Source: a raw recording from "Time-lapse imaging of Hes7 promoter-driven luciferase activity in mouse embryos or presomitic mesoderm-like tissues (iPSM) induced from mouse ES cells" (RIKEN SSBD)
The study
Hes7 is a core gene of the mouse segmentation clock, which times somite formation from the presomitic mesoderm. The collection images a Hes7 reporter in iPSM colonies and in E10.5 embryo explants, with or without the BET inhibitor I-BET 151 (20 µM); treated and control samples were recorded on different days.

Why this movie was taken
It is the iPSM recording without test compound. One colony induced from E14TG2a mouse ES cells (2 days BMP4, then CHIR99021 + LDN193189) is filmed from about day 4 of differentiation in 1 mM luciferin, on glass (fibronectin coating inferred). Left: bright-field. Right, same field: bioluminescence of destabilised luciferase driven by the Hes7 promoter; brighter means more reporter activity. The circular border is the edge of the field of view. 325 frames, 5 min 14 s apart, 0 to 28 h 16 min, luminescence paired to bright-field by frame number. Each luminescence frame sums 270 s, so faster changes are blurred. Cosmic-ray spikes and background were reportedly removed. Contrast is fixed within each channel (luminescence gamma 0.8), so brightness compares over time but not between movies. Enlarged 2x; pixel size is uncertain.

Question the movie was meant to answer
How does Hes7 promoter activity behave over time and across an untreated iPSM colony, and how does the colony's appearance change meanwhile?

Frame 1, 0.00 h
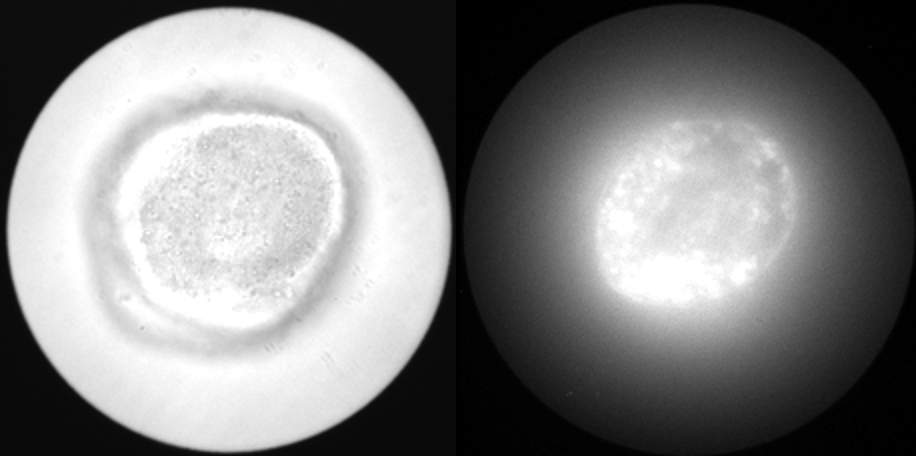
The system is a ball of mouse ES cells steered toward presomitic mesoderm: BMP4, then Wnt activation by CHIR99021 with BMP receptor blockade by LDN193189. In embryonic presomitic mesoderm, Hes7 protein represses its own promoter. Because transcription, splicing and translation take time while mRNA and protein are short-lived, this delayed feedback cycles about every 2 to 3 hours, and Notch signalling keeps neighbours in step. Here the Hes7 promoter drives destabilised luciferase, so light follows recent promoter activity with some lag. The recording asks whether an untreated colony pulses, whether its cells act together, and how long this lasts as the tissue changes shape.

The colony starts as a compact, cohesive mound with a smooth, rounded edge and no obvious outgrowth onto the glass. Its cells already have the Hes7 promoter on, consistent with PSM-like identity, but unevenly: activity is highest along one sector of the rim, continues as patches of bright cells up an adjoining flank, and is weaker in the centre. That sector may be at a different clock phase, contain more PSM-like cells, or simply be thicker; one frame cannot decide. The surrounding glow is probably scattered or out-of-focus light, since bright-field shows no cell sheet there.

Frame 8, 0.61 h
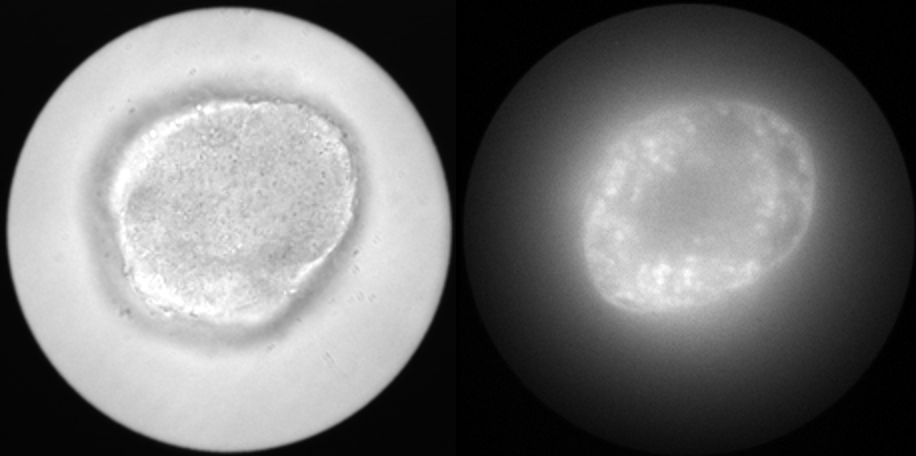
The colony's Hes7 reporter output is falling, as expected if many cells have entered the repressed part of the clock cycle: Hes7 protein shuts its own promoter while the destabilised luciferase already made decays. Light drops on all sides at a nearly steady rate, and the whole field loses about 16% by 0.61 h. The strongest rim sector fades from a continuous glow into separate bright patches, although it starts too bright to record fully, so its true loss is larger than it looks. The centre loses about 30% of its light per area and becomes a dim core inside a brighter ring. One decline does not prove oscillation; luciferin or temperature settling early in the recording could also contribute.

The colony is also spreading, its outline about 13% wider while remaining cohesive. Its cells are probably gripping the substrate, likely through integrins on fibronectin, and flattening the mound. Thinning explains part of the dimming, since light summed inside the widening outline hardly changes while light per area drops. The scattered glow outside fades by about a quarter, however, so total light output has probably fallen too. The initially strongest sector remains the brightest, so its advantage is not yet explained by phase alone.

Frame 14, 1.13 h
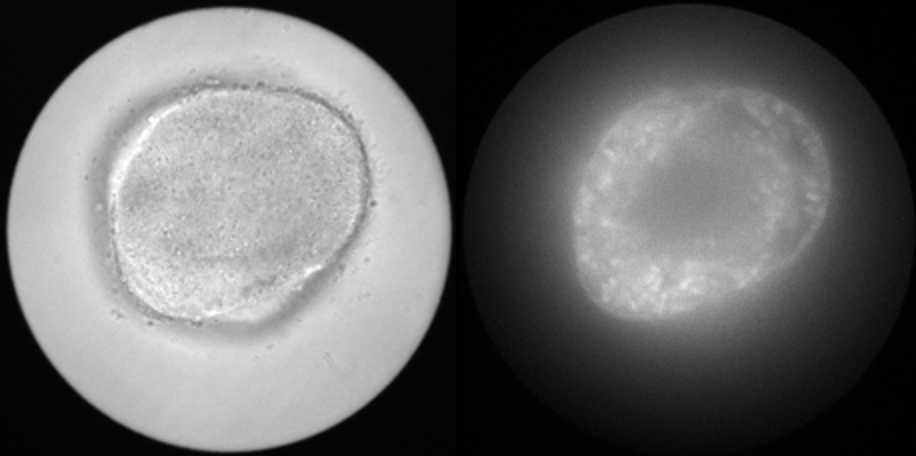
The colony's Hes7 reporter output keeps sinking, losing about another 14% across the field, and begins to slow only near 1.1 h, with no rebound yet. Most cells are therefore probably still in the low part of a cycle, with luciferase decay outpacing new synthesis. The strongest sector loses its most intense patches yet still leads, and the scattered glow outside dims by nearly a third as the mound flattens. Bright patches fade roughly where they are, with no travelling wave, so neighbouring regions are declining together.

The cells also keep spreading steadily as one cohesive sheet, widening the colony by roughly another 10%. On the flank opposite the patchy one, the rim pulls away from an inner arc of bright cells, widening the dim zone between them, so the margin is probably advancing by stretching or cell movement rather than by growth, which would be slow for this timescale. The dim core broadens too. Thinning may contribute, as may fewer Hes7-active cells or low oxygen, which luciferase needs; these frames cannot separate them.

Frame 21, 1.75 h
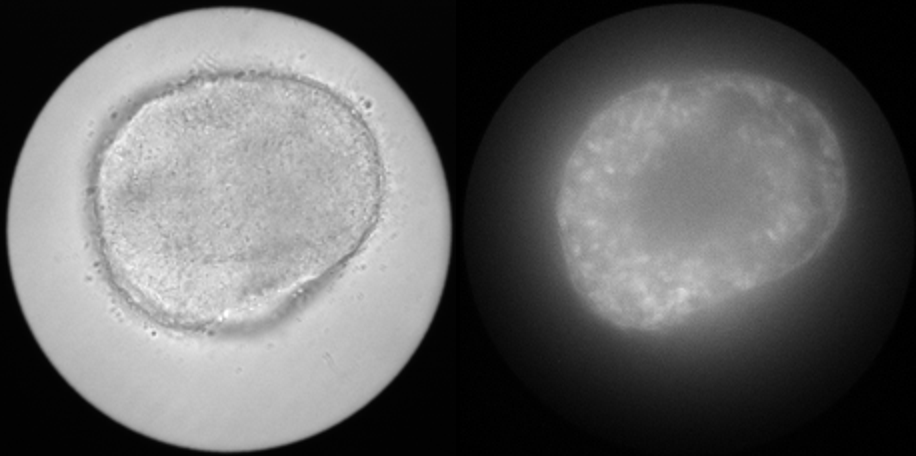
The colony's Hes7 reporter is nearing a low plateau: losses are now small, about 5% of the field's light, and no colony-wide rise has begun. Luciferase synthesis may therefore be close to balancing decay, as expected near a clock trough, although a non-cycling baseline would look the same. The strongest rim sector loses more of its intense patches, but averaged by sector the whole ring dims together, by about 10 to 13% per area, and the strongest sector keeps its lead. The core loses least, about 7%. Neighbouring patches still show no ordered sweep that would suggest a travelling wave.

The cells keep spreading without a pause, widening the colony by about 10% as a cohesive sheet. The dark band outside its edge narrows in bright-field, probably because the steep margin is flattening. On the flank opposite the patchy one, the inner bright arc now moves outward along with the rim, suggesting that the interior is stretching too, not just the edge. With area up by roughly a fifth, thinning could explain most of the remaining dimming, so total promoter output may already have nearly stopped falling.

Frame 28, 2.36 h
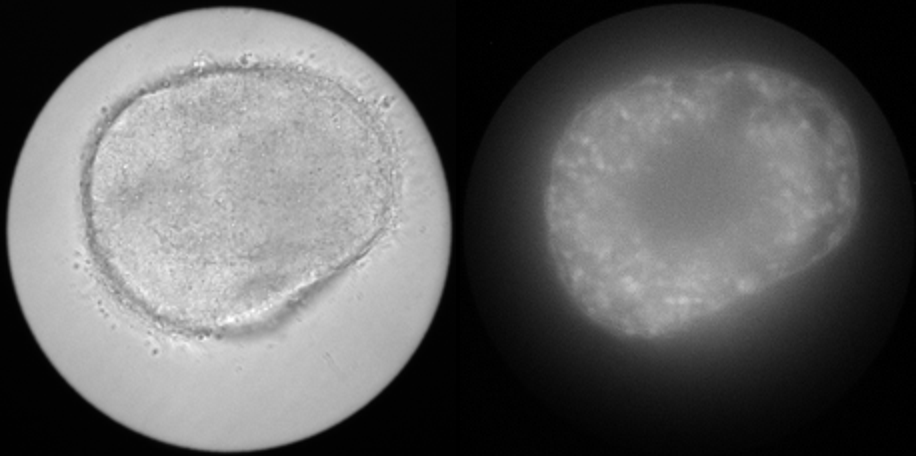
The colony's Hes7 reporter is close to its low point, with the first hint of local recovery. On the flank opposite the patchy one, the inner arc fills in with more bright cells and holds its brightness per area, while the rest of the ring dims by another 10 to 14% as the sheet widens. The formerly strongest sector loses its intense patches and much of its lead over that flank, from about 50% to a third, though it remains the brightest sector. Since spreading should dilute light per area, the flank's steadiness probably reflects renewed promoter activity there, though cells flattening into focus could contribute. The sectors may therefore be slightly out of phase, but the change is too small to call a new cycle, and no ordered wave crosses the ring. The core stays dim, and a dim gap now links it more clearly to the rim between the two flanks.

The cells keep spreading cohesively, widening the colony by about 7%, but unevenly. Where the recovering flank advances, its dark bright-field edge fades, probably as the margin thins. The straighter edge beside the formerly strongest sector keeps its heavy shadow and barely advances, so it probably remains steep and less well spread.

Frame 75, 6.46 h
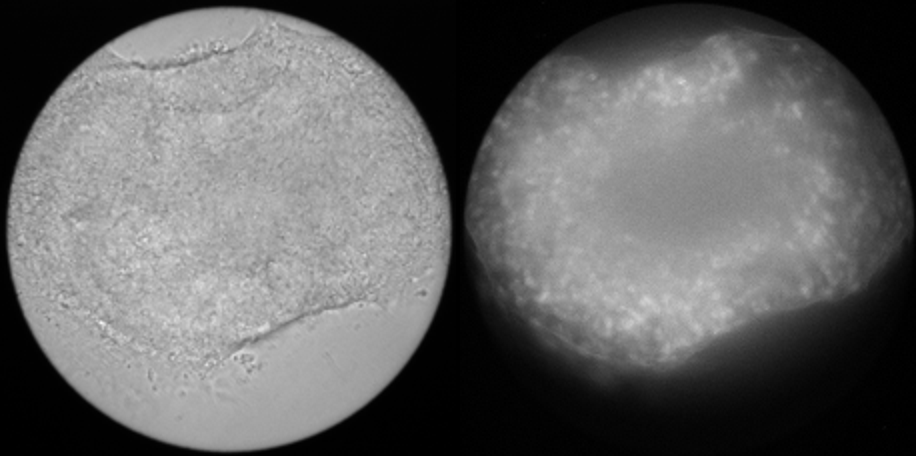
The colony's Hes7 promoter is now clearly cycling, as delayed self-repression predicts. From a trough near 2.9 h, the field brightens to a high around 4.1 to 4.4 h, sinks to a low near 5.4 h, and is at its next high by about 6.5 h, a spacing of roughly 2.2 hours. A fall that reverses while the colony keeps spreading cannot be explained by thinning or luciferin settling. The patchy flank, the core and the rim beside the upper concave margin rise and fall nearly together, probably through Notch coupling. The flank opposite the patchy one lags: its inner cells peak about 15 to 30 minutes after the core and its outer cells about 45 to 60 minutes after, so a phase wave runs outward across that side. In other iPSM colonies, Hes7 waves also spread from centre to periphery, the centre resembling posterior PSM and the edge anterior PSM [PMC5869006]. On the patchy flank, outermost cells instead fade slightly before those nearer the core. The core pulses as strongly as the ring in proportion to its own light, but its glow is diffuse, so cells out of focus and scattered light from the ring may both contribute.

The cells spread beyond the field on both flanks, so total output can no longer be measured. Two margins lag and become concave, perhaps held taut or poorly attached while neighbours advance around them.

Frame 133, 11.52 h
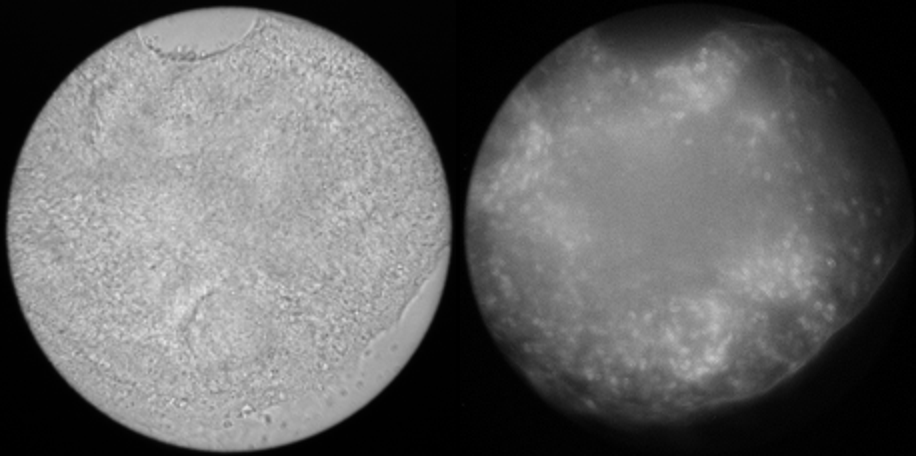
The Hes7 clock is still running at 11.5 h, but different parts of the colony now keep different time. The core and the rim beside the upper bay are high near 9.0 h, low near 10.2 h and high again by about 11.5 h, a period near 2.5 h. The flank opposite the patchy one runs later each cycle: its inner cells peak at about 7.1 and 9.6 h and its outer cells at about 7.4 and 10.0 h, so a phase wave sweeps outward there and the lag behind the core grows from roughly half an hour to nearly an hour. That is how anterior PSM cells behave as they slow and mature, and in other iPSM colonies the edge is the anterior-like side [PMC5869006]. The lower part of the patchy flank instead runs faster, with highs near 6.5, 8.6 and 10.6 h, and now leads the core by almost an hour. Coupling is therefore too weak or too local to hold the colony to one phase, although cells moving past a fixed place could add to the difference. The ring looks broken into bright domains set inward from the edge. Cells at the outer edge of the lagging flank are mostly dim with scattered bright individuals, perhaps because they are thin, near their trough or losing PSM identity.

The cells largely fill one concave margin into a smooth convex front; the upper bay shrinks early and then holds. A curved crease forms around a rounded mass that coincides with a bright reporter patch near the filled-in margin, so cells there are probably folding or condensing. This could be an early, somite-like step, but local crowding would look similar.

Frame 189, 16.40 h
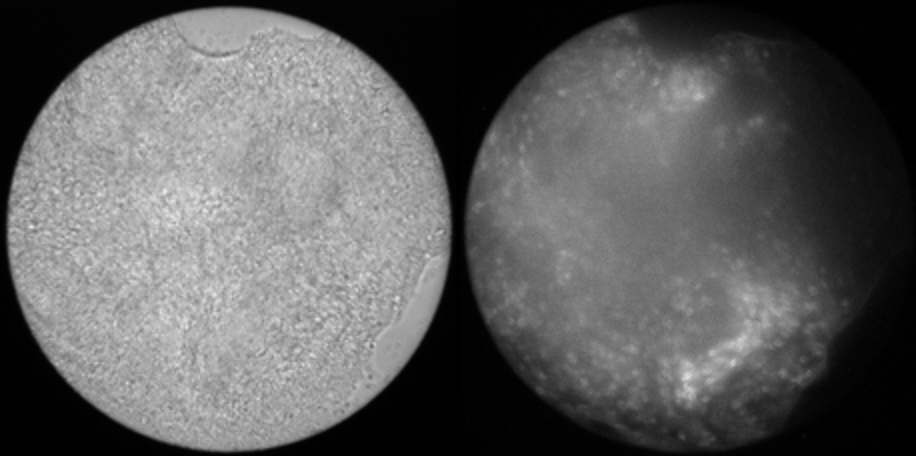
The Hes7 clock still runs at 16.4 h, but fewer cells take part. The core and main bright domains are high near 13.6 to 14.3 h, low around 15 to 15.4 h and high again at about 16.1 to 16.5 h, so the period remains about 2.4 to 2.6 h. The lower part of the patchy flank keeps its faster beat, with highs near 12.8 and 15.1 h, and is now about half a cycle out of step, bright while the main domains are low. The lagging flank opposite gives a last clear high at about 12.3 to 12.8 h. Its outer part then goes dark and stays dark, although bright-field still shows cells there. They have probably left the PSM state, as embryonic PSM cells do when Hes7 cycling stops at somite formation; in other iPSM colonies the somitic gene Uncx4.1 comes on outside the Hes7 domain [PMC5869006]. Damage or local oxygen shortage remain possible.

A sharp border separates this silent flank from the domain beside the upper bay. Within the flank, a small surviving cluster is brightest around 15.1 to 15.5 h and dims as the main domains brighten. It follows the core's 14 h high by more than an hour, so it probably continues this flank's growing delay rather than drifting at random.

The crease around the rounded mass disappears, weakening the earlier somite-like reading. The mass's reporter domain recovers as a narrow band, so active cells are probably regrouping or becoming fewer.

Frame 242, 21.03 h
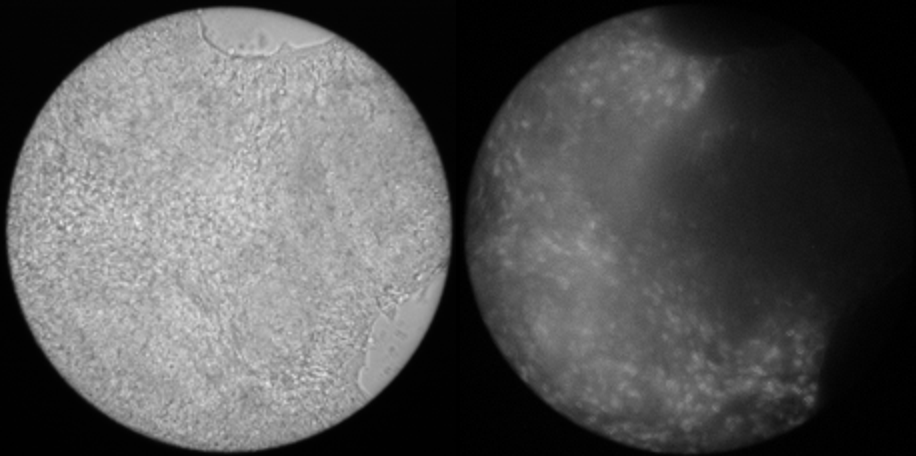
The colony is losing Hes7-active cells from one side. The silent flank has spread inward across most of the core, whose light halves after a last weak pulse near 18.8 to 19 h; the small surviving cluster lingers to about 19.6 h and is then gone. Because the dark region enlarges through a whole cycle without refilling, this looks like lasting shutdown rather than a trough. Bright-field still shows continuous tissue there, so the cells probably left the PSM state in an advancing front, loosely like embryonic PSM maturation. Local stress or low oxygen remains possible, and part of the core's loss may be less scattered light.

The clock persists on the other side with weaker synchrony. The domain beside the lower bay is high around 18.4 to 18.9 h, about 2.5 h after its last high, then breaks into scattered bright cells by 20.2 h. An inner patch on the opposite flank is high near 18.1 h and again near 20.6 h, so it cycles at much the same rate but ahead of that domain.

Both open margins turn ragged, advancing in places and retreating in others. The upper bay widens and the lower one hardly changes, so spreading has stalled there, perhaps under tension.

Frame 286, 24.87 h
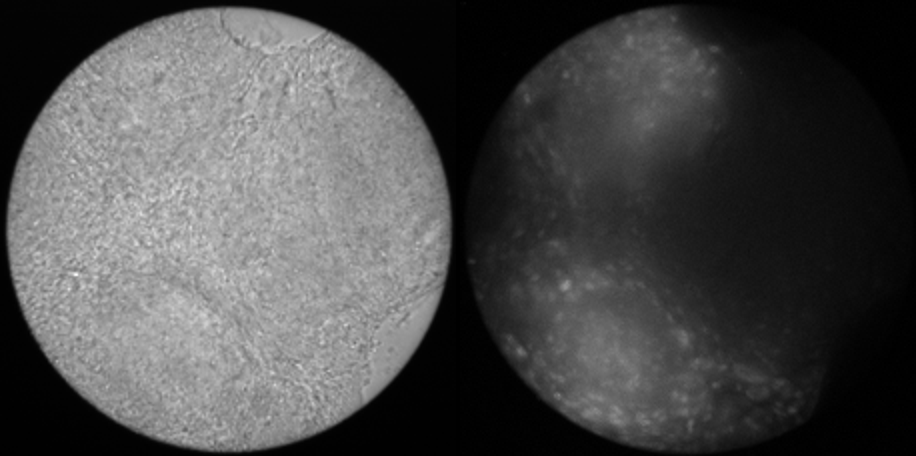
The colony's remaining Hes7-active crescent is breaking into two domains, one beside each open bay, as reporter output in the flank between them falls by about three quarters. Part of this gap is clock phase: a band of cells in that flank is high around 22.7 to 23.1 h, scattered cells farther along it peak nearer 23.4 to 24 h, and both then fade. The steady loss of the underlying glow suggests that fewer cells also remain active, probably as more leave the PSM state. The clock persists, since a narrower arc brightens near the earlier band by 24.6 to 24.9 h, about 2 h later. The large silent region never refills, supporting lasting shutdown.

A curved crease now bounds a rounded mass coinciding with the lower domain, where elongated active cells line the border around a diffuse glow. The tissue is probably folding or condensing, though somite formation is unproven. Cells resume their advance into both bays: the upper loses over half its open area and, from about 23 h, the lower loses nearly half.

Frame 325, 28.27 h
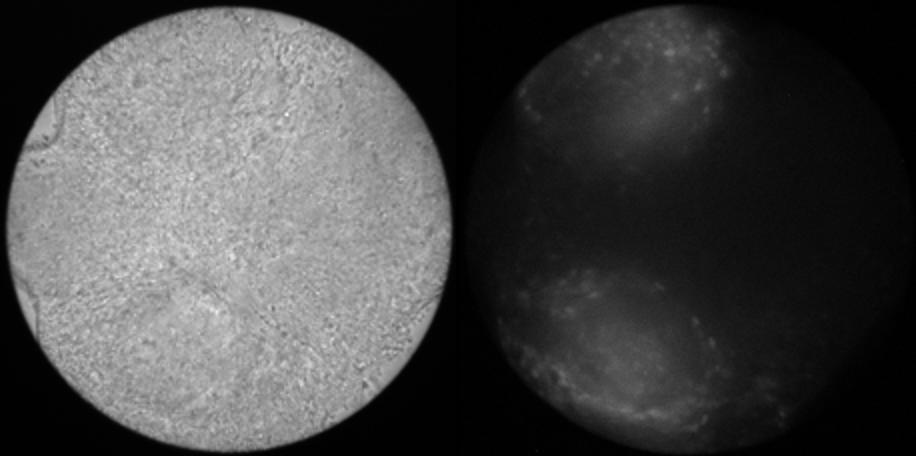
The colony ends the recording with Hes7 activity confined to two shrinking, weaker domains. The flank between them was already dim at 24.9 h; its last faint cells fade from about 25.8 h, are nearly all dark by 27.4 h and do not recover. That fits loss of the PSM state better than a trough, since its highs had been weakening for several hours.

The clock still runs in the survivors. In the upper domain, individual outer cells dim around 26.5 to 27 h, then brighten again by about 27.6 to 28.3 h, a little over 2 h after their last high, while deeper tissue keeps a diffuse glow. In the lower domain, the diffuse centre is slightly higher near 25.2 and 27.6 h, and the outer margin brightens from about 27.4 h while cells along the inner border thin out to a few, so its parts cycle unevenly and fewer take part. The rounded mass persists, but no separated somite appears.

Cells nearly close both old bays, yet new smooth-edged gaps open on either side of the newly silenced flank from about 26.2 to 26.5 h. The sheet is probably retracting there under tension, even as it advances elsewhere.

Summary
Cells in this mouse iPSM colony run the segmentation clock. From other work, Hes7 protein represses its own promoter after a delay, and Notch coupling keeps neighbours in step. Hes7 reporter activity falls from 0 to about 2.9 h, partly because the mound flattens, then pulses every 2.4 h or so, with highs in the core near 4.3, 6.5, 9.0, 11.5, 14.0 and 16.5 h. The pulses are not simultaneous: on the flank opposite the patchy one a phase wave runs outward, its lag behind the core growing from about 15 to 60 minutes at the inner part and 45 to 75 minutes farther out by about 10 to 12 h, while the lower patchy flank beats faster, near 2.1 h, and is half a cycle out of step by about 15 h. The lagging flank is the first to go silent, after a last clear high at 12.3 to 12.8 h. Silence spreads across most of the core by 21.03 h, the patchy flank dims from 21 h and is nearly dark by 27.4 h, and two weak, still-cycling domains remain at 28.27 h. Meanwhile, the cells spread cohesively beyond the field and nearly close two bays, while new gaps open late. The lost activity probably reflects exit from the PSM state.

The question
The movie answers most of it. It clearly shows that the Hes7 promoter oscillates regularly in an untreated colony, with about seven colony-wide pulses before 20 h. The companion colony in I-BET 151, filmed on a different day and sampled from later in its recording, shows no comparably regular whole-field pulse, only small, mostly irregular swings. Across the untreated colony, activity is nearly synchronous on one side but delayed on the other by 6.46 h, split between regions with different periods by 11.52 h, and confined to two domains at 28.27 h. Bright-field clearly shows a compact mound (0.00 h) becoming a sheet that fills most of the field (21.03 h), with a rounded mass at 28.27 h but no separated somite. It does not show why cells go silent, because no fate or viability marker is present. Total output cannot be measured after the cells leave the field, and changing thickness and scattered light limit comparisons of brightness.

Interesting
1. The flank that falls silent first is the one whose clock was running late. Its highs come about 2.5 to 2.7 h apart, against about 2.4 to 2.5 h in the core, so its delay grows for several cycles before it stops; the lower patchy flank fits about five cycles into the core's four. Slowing before arrest is known from zebrafish PSM cells [PMC11643631], and in other iPSM colonies the phase lags toward an anterior-like periphery [PMC5869006]. The lag is clear; the link to differentiation is a guess, and cells moving past fixed positions could distort the periods. Single-cell tracking with a second reporter for Mesp2 or Tbx6 would test it.

2. Hes7 activity persists longest in two domains, and the lower one coincides with a rounded mass with elongated active cells along its border. Thicker tissue may retain Wnt, FGF or Notch signalling, all of which iPSM oscillations need [PMC5869006], or simply yield more light. The overlap is clear; the cause is uncertain. Optical sectioning and staining for TBXT, TBX6 and MEOX1 would help.

3. Smooth-edged gaps open beside the late-silenced flank around 26.2 to 26.5 h, after that flank has lost over 80% of the light it had at 21 h. Differentiating cells may change contractility or adhesion. The timing is suggestive only; laser cuts and low-dose blebbistatin could test tension.

